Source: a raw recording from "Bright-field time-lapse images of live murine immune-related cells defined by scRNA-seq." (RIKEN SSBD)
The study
The depositors filmed single live mouse cells, then isolated them with an automated cell picker and profiled them by single-cell RNA sequencing, which gave each cell its type. One set covers three cell lines (T cell, leukemia, hematopoietic progenitor), the other primary blood CD4+ T, CD8+ T and B cells.

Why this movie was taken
It is one recording of many in a collection pairing live-cell images with sequencing-defined types, and was not chosen for any event. It shows one cell assigned to the leukemia line; the three lines were apparently imaged as a mixture (inferred from the file name). No treatment, stimulus or control is recorded. Greyscale bright field, 20x objective, one focal plane, no fluorescent marker; brightness is optical contrast and depends on focus. 30 frames, 1 min apart, 0 to 29 min. The field is 32 x 32 µm, enlarged 4x to 0.08 µm per pixel, with fixed contrast and no frames dropped or averaged. The crop appears to be re-centred on the cell, so travel cannot be measured and surrounding objects may shift. Any other cell in view is of unknown type.

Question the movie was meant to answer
What do the shape, surface and internal texture of this cell look like over 29 min, and do they change?

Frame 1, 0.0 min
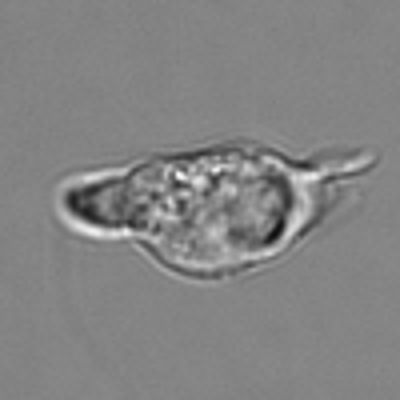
This is a single mouse leukemia-line cell, living and unstimulated as far as the record says. Leukocyte-lineage cells like this are shaped by a contractile actin-myosin cortex under the plasma membrane: actin polymerization pushes protrusions out, myosin pulls the body in, and adhesion lets thin processes stay anchored. Without a marker, contrast comes from refractive differences between membrane, nucleus, organelles and medium. The recording asks whether shape, surface and internal texture hold steady or remodel over 29 min, in a cell whose identity comes from its transcriptome.

The cell is already polarized rather than round, stretching about 25 µm from tip to tip. One end forms a blunt, smooth-edged lobe with few granules, probably a pseudopod or a large bleb, while the other draws out into a thin process with a faint, flat veil beside it, perhaps a lamella or a retraction fibre with membrane. Granules and vesicles crowd the body next to the lobe. A smoother, rounded region with a dark margin lies toward the thin process and is probably the nucleus, although a large vacuole would look similar. The outline is continuous, with no sign of lysis or fragmentation. One frame cannot say which end leads.

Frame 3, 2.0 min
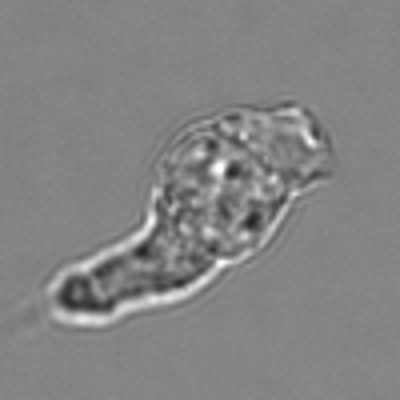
The cell now shows the front-rear layout of a crawling leukocyte, and it built the front within two minutes. The end that carried a thin process first threw out short, spiky ruffles by 1 min, then spread into a broad, thin, nearly granule-free lamella with a folded rim, probably pushed out by Arp2/3-branched actin under Rac control, which T cells need to extend a lamellipodium [PMC2808253]. The opposite lobe lengthened into a narrow, smooth-sided tail with a knob at its tip. This corrects my first guess of a pseudopod or bleb: it is more likely a uropod, squeezed by RhoA-driven myosin II. A faint strand trailing from the knob could be a retraction fibre. The long axis also swung as the new front formed off to one side.

The cell is really travelling. The static background pattern allows the re-centring to be undone, and against it the body centre moved about 12 µm toward the new front in two minutes while the tail tip followed by about 10 µm. The lamella end therefore leads and the tail is carried behind.

The round compartment just behind the lamella is probably the nucleus, its dark spots perhaps nucleoli or heterochromatin, although a focus shift could have sharpened them. Granules pack the neck behind it, as in other migrating leukocytes.

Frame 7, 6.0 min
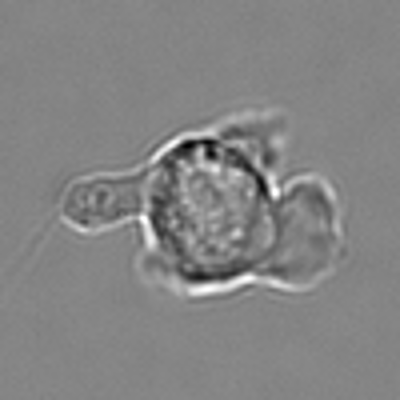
The cell keeps one stable rear while rebuilding its front almost every minute. By 3 min the lamella had opened into a broad fan with a ribbed rim, probably actin ruffles. By 4 min it was folded sheets with a pointed corner, and by 5 min it had pulled back into a compact lobe. Such turnover fits bursts of actin assembly alternating with myosin contraction and weak adhesion. Travel slowed with it: the body centre gained about 6 µm from 2 to 4 min but only about 2 µm in the next two minutes.

By 6 min the body has rounded to about 10 µm and gathered most of the granules. A smooth, nearly granule-free lobe bulges from the front beyond a tight notch, either a bleb filled by cortical squeezing or a new pseudopod, with ruffled veils on other flanks. The tail has swung sideways by about 4–5 µm within the last minute, so it is not firmly stuck along its length. It has also turned paler and thin-rimmed, so it has probably flattened or emptied, though it may have tilted relative to focus as it swung. The straight strand at its tip supports an anchored retraction fibre. The dark spots I assigned to the nucleus did not persist, so they were more likely vesicles or surface folds.

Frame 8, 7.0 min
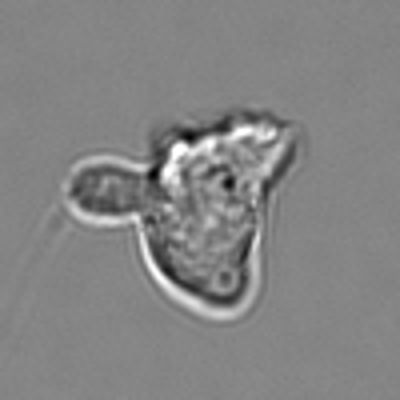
The cell has taken back its granule-free front lobe within a minute and moved its protrusive activity to the flank, so the front is repositioned while the tail stays put. The body is now a wedge about 16 µm long, lying across the tail axis. One side carries a rough, folded crest ending in a pointed corner, where a ruffled veil already stood at 6 min, so actin assembly probably strengthened there as the lobe collapsed. The opposite side has swelled into a smooth, rounded bulge that contains granules, which fits cytoplasm pushed by myosin contraction. The cell could also have rolled partly about its tail. The lobe's quick loss suits either a bleb or a pseudopod.

The tail is stubbier, with a thicker rim and darker interior, which weakens my idea that it had emptied; tilt or focus fits better. Its strand now looks curved and doubled, perhaps a slackened retraction fibre. A ring about 2 µm wide in the bulge is probably a vacuole or macropinosome.

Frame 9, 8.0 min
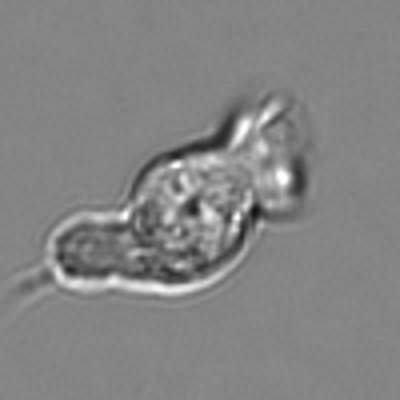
The cell has returned to a front-to-rear layout, gathering its protrusive activity at the end opposite the tail and stretching to about 24 µm. The crest that ran along the flank has smoothed out, while upright folds and a blunt, ruffled lobe now project beyond a tight notch, at the place where the pointed corner stood. This fits actin assembly dying down along the flank and persisting at one site. The front is blurred, so it may be lifted off the substrate rather than spread on it.

The whole rear has pivoted to achieve this. The tail swung sideways by about 6 µm within the minute while the body centre moved less than 3 µm, so the cell turned largely about its middle and front. The flank bulge is gone, and the body is again a rounded, granule-packed mass about 10 µm across. One edge of the body now runs smoothly into the tail, with granules near the junction, so the bulge was partly swung into line with the tail and partly emptied, probably by myosin contraction pushing its cytoplasm along the axis. The tail keeps its strand, which is thicker at its base, supporting a lasting rear. The ring is no longer identifiable, so its fate is unknown.

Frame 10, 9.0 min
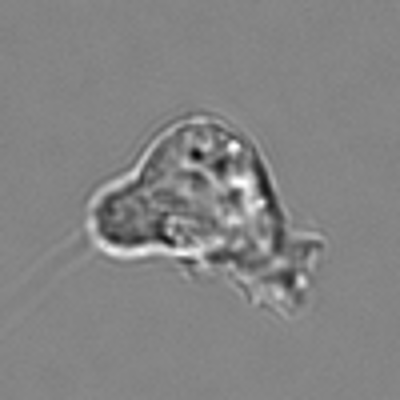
The cell has shifted its front again, swinging it toward the other flank while the rear holds. The upright folds and blunt lobe of 8 min are gone. A compact, pointed ruffle now projects at a new angle to the tail, and small spikes line the flank between them, so actin assembly probably died at the old site and restarted along this side. The new front is sharper, so it may lie nearer the substrate, though partial rolling about the tail could also reposition it.

The opposite flank is left as a smooth dome. It lies within the ground the body already covered at 8 min, so it is the shoulder exposed when the old front withdrew rather than a new outward swelling. The cell has shortened to about 19 µm. The tail is now a broad-based stub whose tip has advanced about 2 µm, which fits myosin contraction driving its contents into the body. Its strand runs straight again for at least 10 µm, suggesting a retraction fibre pulled taut as the rear withdrew.

Vesicle-like spots have collected in the dome and toward the front, outside a curved boundary that may be the nuclear edge.

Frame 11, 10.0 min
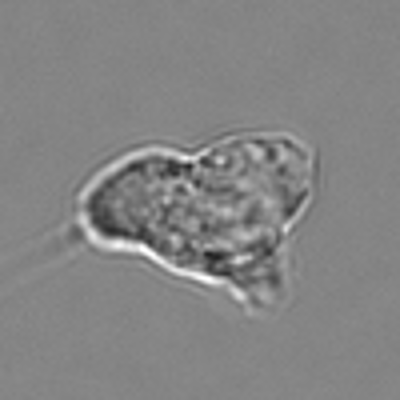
The cell has moved off toward a new front beside the old one while dismantling the ruffles along its flank. The body centre advanced about 5–6 µm in this minute and the tail tip about 4–5 µm, so front and rear travelled together. The dome of 9 min is gone. A broad, thin-rimmed lobe now projects opposite the tail, with vesicles reaching close to its margin, so the dome's cytoplasm was probably squeezed forward into it. Its smooth edge suits pressure-driven expansion better than the earlier folded sheets, though a flattening pseudopod is possible. The pointed ruffle has shrunk to a short stub, still near its old place on the dish, and the flank spikes have been replaced by a smooth edge, which suggests local actin assembly declined.

The tail has broadened into a thick-rimmed rear half that meets the lobe at a notch on one flank, perhaps a local cortical constriction. Its new position overlaps ground the body held at 9 min, so part of this rear was probably body that the advancing front left behind, and the tail is no longer emptying as I proposed at 9 min. Its strand persists as a dark core with bright flanks, probably one fibre out of focus, supporting lasting rear anchorage. Granules are more evenly spread, and the curved boundary is no longer clear, leaving the nucleus unplaced.

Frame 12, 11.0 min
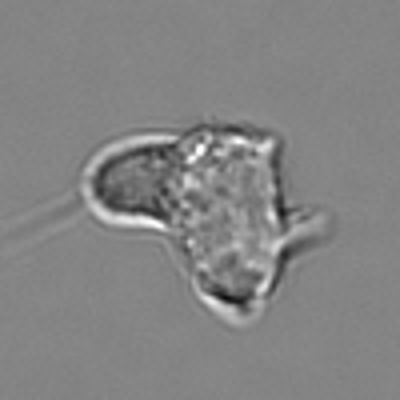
The cell has turned its front half sideways, widening it to about 16 µm across the tail axis while the rear catches up. The leading edge has stayed within about 1 µm of its place on the dish, but the tail tip has advanced about 3 µm, so the cell shortened mainly from behind. The forward lobe has lost about 2 µm along its own flank, leaving a straight, stiff-looking front with a sharp corner. On the opposite flank, the ruffled stub has been replaced by a blunt, smooth-rimmed lobe reaching 3–4 µm beyond the earlier outline, so the advancing rear and the shrinking flank probably drove cytoplasm into it. A narrow, blurred flap about 4 µm long now projects from the front, perhaps a new actin ruffle lifted off the substrate. A faint web bridges the angle between the tail and widened flank, which fits a thin membrane sheet stretched as that side moved outward.

The tail has narrowed and become sharply set off, with granules collected at its base and few inside. The nucleus may sit in this granule-poor rear, although tight cortical constriction could also exclude granules. The strand remains straight, and since 6 min it has kept pointing back to much the same spot on the dish while the rear moved away, supporting continued anchorage. Partial rolling about the tail could account for some of the reshaping.

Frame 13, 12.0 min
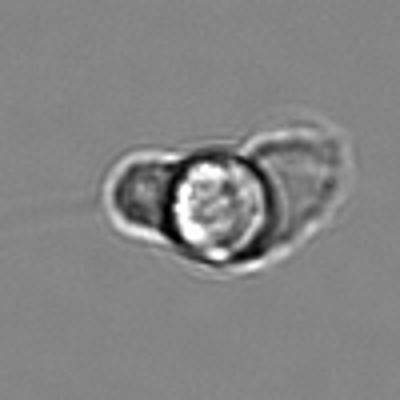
The cell has pulled its contents into a compact ball on the side where it had just widened, and spread a new thin front beyond it, restoring the front-to-rear axis along a new line. The body centre moved about 5–6 µm, and the ball now lies on the ground that the sideways lobe of 11 min covered. That lobe was therefore followed by the body rather than abandoned, while the stiff edge and the other flank were withdrawn. The granular contents form a round body about 7–9 µm across, which probably grew taller as myosin contracted the cortex. Its strong margin and bright crescent fit a thick, lens-like body, although a focus shift could exaggerate both.

Opposite the tail, a low-contrast, nearly granule-free lobe fans out for about 6 µm over the place where the flap stood. It resembles the lamella of 2–3 min, so actin assembly probably spread it, though cytoplasm squeezed from the body could also have filled it.

The tail has shortened from roughly 7 to 5 µm as its tip moved more than 6 µm after the body, which fits contraction of the rear. That weakens my idea that it holds the nucleus, which may instead lie in the ball beneath the granules. The strand is much fainter, so it may have slackened, thinned or left focus; rear anchorage is less certain.

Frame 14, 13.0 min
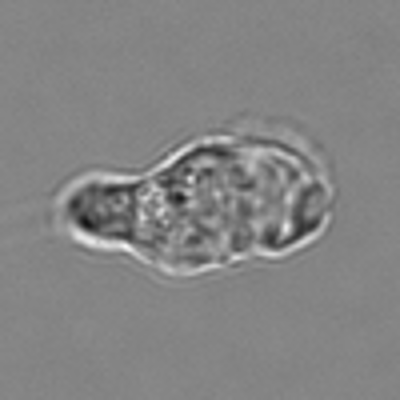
The cell has let its compact ball relax and surge forward, one of its fastest advances so far: the body centre moved about 7 µm in this minute and the tail tip about 5–6 µm. The granular contents now fill the ground where the thin lobe fanned out, so that lobe was the path the body took. The ball's heavy margin and bright crescent are gone. In its place is a mottled, flatter-looking body about 10 µm wide, tapering smoothly into the tail. Cortical tension probably eased, letting cytoplasm enter the lobe made at 12 min; a focus shift could account for some of the lost contrast, but not for the changed outline.

The front is now a blunt cap beyond a shallow notch, crossed by a curved crease, with a faint veil along one flank. It reaches about 7 µm beyond the edge of the earlier lobe, so the crease and veil mark membrane folded on an advancing front rather than a lamella being drawn back.

The tail is about 6 µm long and now lies where the ball stood a minute ago, so the rear was rebuilt from ground the body had just left. Fine granules cluster at its neck, a recurring site of sorting between body and rear. Only a faint strand trails from its tip, so anchorage stays uncertain. No clear nuclear edge is visible in the spread body.

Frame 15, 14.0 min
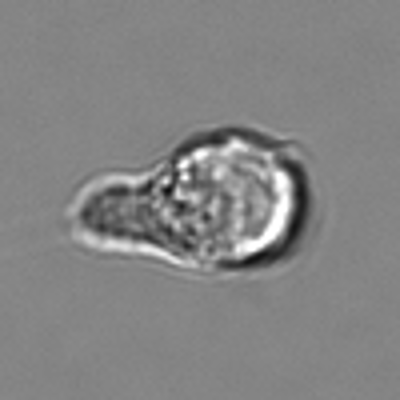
The cell has contracted its front again, drawing in the creased cap and flank veil and rounding the body into a ball about 11 µm across. It has shortened from about 22 to 19 µm. The front now has a thick, strongly refracting edge, while the tail's rim looks much as it did a minute ago. A uniform focus shift is therefore unlikely, and the front has more probably become taller or lifted off the substrate as myosin tightened the cortex. The ball of 12 min, its relaxation at 13 min and this return suggest alternating contraction and spreading, though two rounds do not prove a rhythm.

Only a small pointed flap remains at one front corner, perhaps a leftover ruffle. Unlike at 12 min, no broad lamella lies ahead of the ball.

Granules have gathered in the rear half of the body, leaving a smoother area behind the front edge that could hold the nucleus, although its outline is incomplete. The tail persists, tapering more gradually into the body, but its strand is barely visible, so anchorage remains uncertain.

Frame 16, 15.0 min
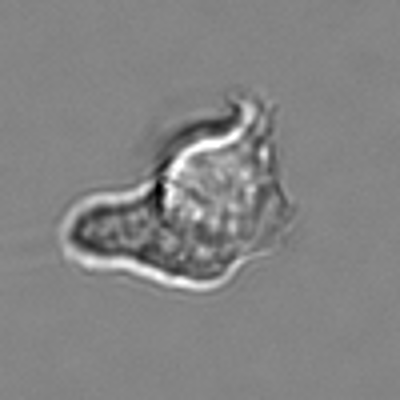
The cell has given up its tense, rounded front edge within a minute, leaving thin, folded membrane in its place. A pointed, frayed ruffle now rises from the flank near where the small flap stood at 14 min and reaches about 3 µm beyond the earlier outline, so that flap may have been a site of renewed actin assembly rather than the leftover I suggested. A nearly granule-free veil about 3 µm deep borders the rest of the front. It lies on ground the ball already covered at 14 min, so it is probably membrane left thin as the thick edge drew its cytoplasm back, rather than a lamella spreading forward. The body centre has barely moved.

This is the second release after rounding and supports alternating contraction and relaxation, but here the front thins in place instead of filling a new lobe.

The strongly refracting margin now lies along the ruffled flank, ending in a sharp notch at the neck, while the other flank holds its line and runs smoothly into the tail. The body has probably tilted or partly rolled as its cortex reshaped. The tail is broader, and a faint strand still trails from it, favouring continued anchorage. Coarse texture crosses the previously smooth area, leaving the nucleus unplaced.

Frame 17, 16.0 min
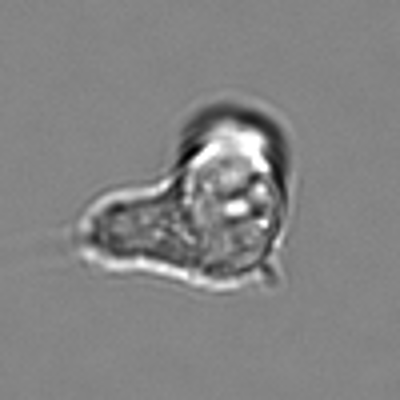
The cell has drawn in its ruffle and veil within a minute and rounded up its front again, this time as a tall dome leaning to the flank where the ruffle stood. That dome has a smooth, strongly refracting rim, while the tail's rim is little changed, so local thickening or lifting explains it better than a uniform focus shift. Myosin contraction probably pulled the thin sheets back and pushed cytoplasm toward that flank. Only a short spike remains at the opposite front corner, where the veil's edge had been, perhaps a retraction remnant. The cell is also stalled: since 13 min its body centre has drifted back by only about 2–3 µm, so the front is being remade without any advance.

This third refractile rounding, after 12 and 14 min, strengthens the case for alternating contraction and relaxation, but one-minute sampling is too coarse to establish a two-minute period.

Several highly refractile spots, about 1–2 µm across, have appeared behind the front edge. They may be macropinosomes closed from collapsing ruffles, or folds on the upper surface. Fine granules still gather at the neck, and the tail's faint strand persists, favouring continued anchorage.

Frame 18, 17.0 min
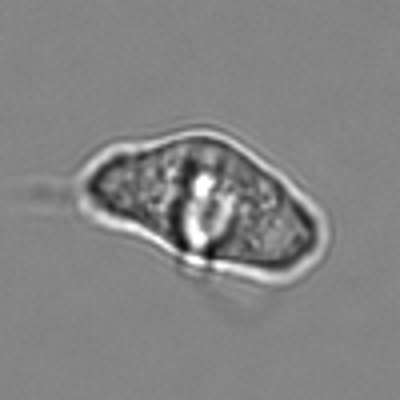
The cell has released its rounded dome for the third time, and now pushes a thick, blunt lobe forward instead of a thin sheet, ending its three-minute stall. The lobe reaches about 4 µm beyond the earlier outline on the side away from the dome, and the body centre has moved about 5 µm toward it. It has become a smooth spindle about 20 µm long, with granules on both sides of its middle and no clear neck. Myosin tension at the dome probably eased, so its cytoplasm flowed along the axis and filled the new front. The front rim now resembles the tail's, suggesting both ends lie at similar height.

A strongly refracting loop about 6 µm long crosses the mid-body and meets one flank, where a small knob and faint veil project. This continuity suggests a surface ruffle or deep membrane fold, perhaps left by the collapsing dome. It weakens my macropinosome reading of the 16 min spots, although a large vacuole remains possible. The opposite flank bulges, so this does not look like a cleavage furrow.

The tail's strand is clearer and thicker at its base, favouring continued rear anchorage.

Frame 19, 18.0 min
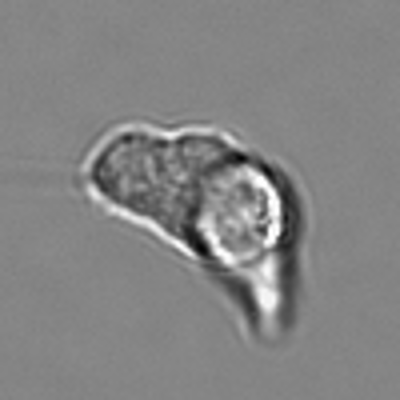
The cell has gathered its forward half into a ball about 7 µm across that sits where the blunt lobe of 17 min had pushed out, while the flank behind it was withdrawn and the tail tip came forward by more than 4 µm. The lobe was therefore filled and rounded up in place rather than lost, as the rest of the body caught up with it. A thick, blurred protrusion about 6 µm long has grown out at a steep angle to the tail axis. It emerges near the front end of the faint veil of 17 min, so actin assembly probably strengthened there, with cytoplasm squeezed from the rounding front helping to fill it. The blur suggests that it rises off the substrate.

The mid-body loop is gone in its 17 min form, and a strongly refracting rim now outlines the ball. That favours a surface fold absorbed into the rounding body over a vacuole, though the rim could also follow a raised nucleus.

This is the fourth strongly refractile rounding in this run, again after a one-minute release, but now rounding, protrusion and forward travel coincide, so they are not strictly alternating states. The rear stays broad, finely granular and thin-rimmed, so the thickening is local to the front. Its strand is fainter, leaving the strength of anchorage uncertain.

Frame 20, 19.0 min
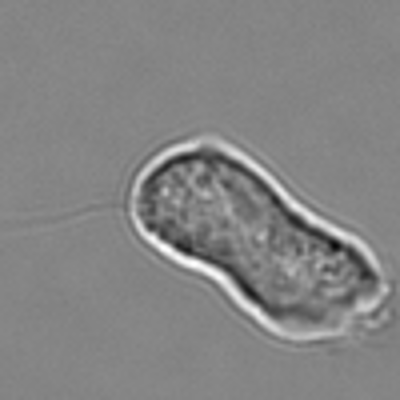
The cell has released its rounded front for the fourth time, and this time nearly the whole body joins in. The ball and the steep, blurred protrusion of 18 min are gone, replaced by a smooth, shallow-waisted cylinder about 22 µm long, angled between their directions. Its front reaches about 4 µm beyond the earlier outline. Cortical tension at the ball probably eased, letting cytoplasm fill the base of that protrusion and spread along the body, whose rear has widened by about 1–2 µm. Its rim is now thick and resembles the flanks', so the body is probably more even in height, though a focus shift could add to this.

Only a small granule-free lobe and a frayed ruffle remain at the front, perhaps a new site of actin assembly or remnants of the withdrawn protrusion. The shallow waist shows no sign of tightening into a cleavage furrow. Granules run the full length, and a smoother mid-body patch is too vague to call the nucleus. The rear strand is clear but wavy, so it remains attached to the cell but is probably slack, carrying little tension. In focus it is a single fine thread, which suggests that the earlier doubled appearance was one fibre seen out of focus.

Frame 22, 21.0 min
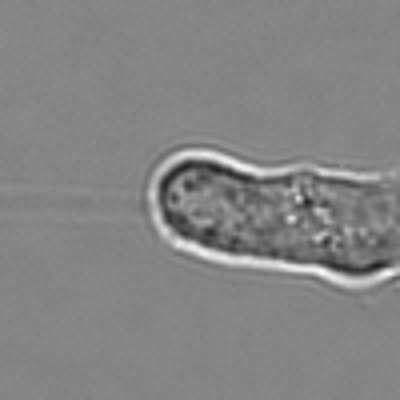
The cell holds its outline for a minute and then shoots forward as a long extension in line with its rear strand. At 20 min the front half kept nearly the same shape, slightly narrower than before, while the waist tightened a little and a sharply bounded region about 5 by 7 µm, packed with coarse refractile spots, appeared inside it. This was a change of internal texture or surface relief, without the swelling or heavy refractile rim of the earlier roundings. By 21 min that boundary is gone and the body is a straight cylinder 7–8 µm wide, more than 20 µm long because its front lies beyond the crop. The rear tip has moved about 4 µm forward in the same minute. Myosin tension probably eased at the front, letting cytoplasm flow forward. The region's quick loss fits a fold or raised part of the body better than a vacuole, though a nucleus briefly in focus is possible. The waist has opened, further evidence against cytokinesis.

The rear first drew to a cone with a straight, thickened strand, so the slack of 19 min was temporary and tension probably returned. The rear has since rounded off, perhaps relieved of that pull. The strand is now faint and blurred, but it still runs straight toward the spot on the dish it pointed to earlier, which favours continued anchorage.

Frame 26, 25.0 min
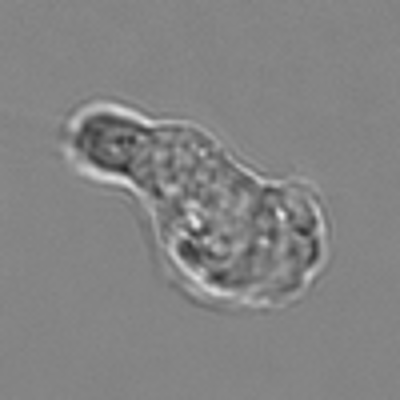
The cell rounds its front again, moves protrusion from flank to flank, then spreads it, while the rear becomes a narrow, granule-poor tail that keeps following. The tail tip advanced about 10 µm over these four minutes. By 22 min the cylinder had pinched into a ball about 11 µm wide beyond a sharp neck, with a lobe angled to one side. Myosin tension probably drove this. The neck soon opened, with granules across it, so it was not a cleavage furrow.

From 22 to 24 min the crop cuts off the leading edge, so its full shape is unknown. At 23 min a strongly refracting edge lay at that limit. By 24 min a smooth dome had swelled on the opposite flank, while blurred folds remained on the first, suggesting competing protrusion sites. The cell is now a club about 23 µm long, turned back toward that first flank. The thin front rim beside a thick tail rim fits a flattened, spread front better than a uniform focus shift. Coarse folds or vesicles hide the nucleus.

The strand stayed visible through 24 min and kept pointing back to one spot on the dish, then tens of micrometres behind the rear, supporting a long fibre still anchored there. It is now very faint and the tail tip is blurred, so the rear may be lifting.

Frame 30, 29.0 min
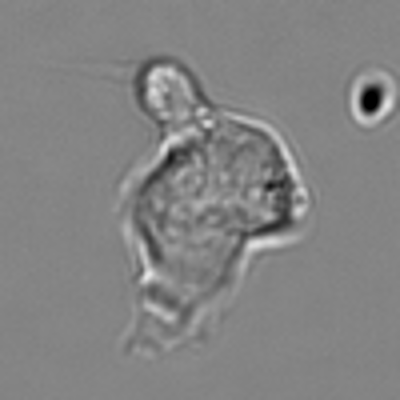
The cell ends the recording by snapping its rear forward while it moves its front once more. From 25 to 28 min the tail tip advanced only about 5 µm and the cell stretched to about 26 µm. In the last minute the tail tip shifted about 12 µm while the body centre moved only about 2 µm, which fits a rapid rear retraction, probably driven by myosin contraction as adhesion gave way. The tail is now a short, narrow-necked knob with its contrast reversed relative to the body, so it has probably changed height. Fine strands run from the knob again, so the rear has kept a fibre, although one frame cannot show whether this is the earlier one.

The front went through a quick series of competing protrusions. At 26 min it had contracted, leaving a spiky ruffle at one front corner and a blurred veil at the other. Lifted, ruffled lobes followed at 27 min, and at 28 min a thin sheet spread beyond a strongly refracting arc, probably a fold or thick body edge. Now a largely granule-free lamella with a frayed rim extends at a steep angle to that front, whose site remains as a blunt corner. Actin assembly probably shifted there as the old front contracted.

Over 29 min the cell travelled about 66 µm with its rear trailing, and rear identity and cell integrity persisted while front shape and texture changed almost every minute, without division. The nucleus was never reliably located.

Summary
This leukemia-line cell crawls, with a lasting rear and a front that it keeps rebuilding. The static background pattern allows the re-centring to be undone: the body centre travelled about 66 µm in 29 min, along a path of about 107 µm (including shifts from shape change), and the tail always trailed. Actin assembly probably pushes out sheets and ruffles while myosin contraction pulls them in and drives cytoplasm about, though no marker shows either protein. At 0 min the cell was already elongated. By 2 min its thin process had become a broad lamella, the opposite lobe a uropod-like tail, and the cell had advanced about 12 µm. It then slowed, and from 4 to 8 min it remade its front with little progress while the tail swung sideways. It advanced again from 9 to 13 min, stalled from 13 to 16 min, and moved on from 17 min. At 12, 14, 16 and 18 min the front gathered into a strongly refractile ball or dome; weaker rounding occurred at 6 and 22 min. From 24 to 29 min competing sites ended in a lamella at a steep angle to the previous front, and in the last minute the tail tip snapped forward by about 12 µm. The cell neither divided nor lysed.

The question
The movie answers this partly. Shape and surface are clear: the cell is polarized, about 19–26 µm from tail to front, with a smooth tail and a front that varies from lamella to ruffle, lobe or ball. Both change almost every minute, as 0, 9, 13, 18 and 29 min show. The tail's trailing position and the cell's intact outline persist. Internal texture also changes: granules spread, cluster or leave smooth areas (9, 13, 18 min), and a sharply bounded region appeared at 20 min without a matching change of outline. This is less certain, because folds, cell height and focus alter contrast in a single plane. The nucleus was never reliably located. This behaviour may not typify the leukemia line: three other recordings of it show rounder cells that travelled about 1, 10 and 17 µm in the same time.

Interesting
1. The front rounded into a refractile mass at alternate minutes from 12 to 18 min. This could be an actomyosin contraction cycle. I am confident of the four roundings but not of a rhythm: at 20 min the front neither swelled nor became more refractile, and alternation this strong in refractile area arises about a quarter of the time when the frames are shuffled. Travel stalled at 14 and 16 min but not at 12 and 18 min, so rounding is not simply a pause. Imaging every 2–5 s with a myosin light-chain reporter, with and without ROCK inhibition, would test it.

2. A strand trailed from the tail through most front changes, wavy at 19 min and straight at 9 and 20 min. It usually looks doubled, but it was a single fine thread at 19 min, so it is probably one fibre often seen out of focus. From 6 to 24 min its lines converge on one spot on the dish, near where the cell began, to within about 2° (median). This supports a retraction fibre anchored there and drawn out to roughly 45–50 µm, as migrating cells leave long, thin retraction fibres in their wake [PMC9786993]. The anchor itself lies outside most frames. Wider-field imaging with a membrane dye and interference reflection, followed by laser cutting, would show contact and tension.

3. Granules often gathered at the neck and were sparse in the tail (11, 13 min), but not always: they filled the rear at 18–19 min. In migrating dendritic cells lysosomes move to the uropod [PMC8184920], so a granule-poor tail is not a general rule. Cortical constriction might sort them here, or the nucleus might exclude them. My confidence is low. Three-dimensional imaging with nuclear and lysosomal dyes would distinguish these.

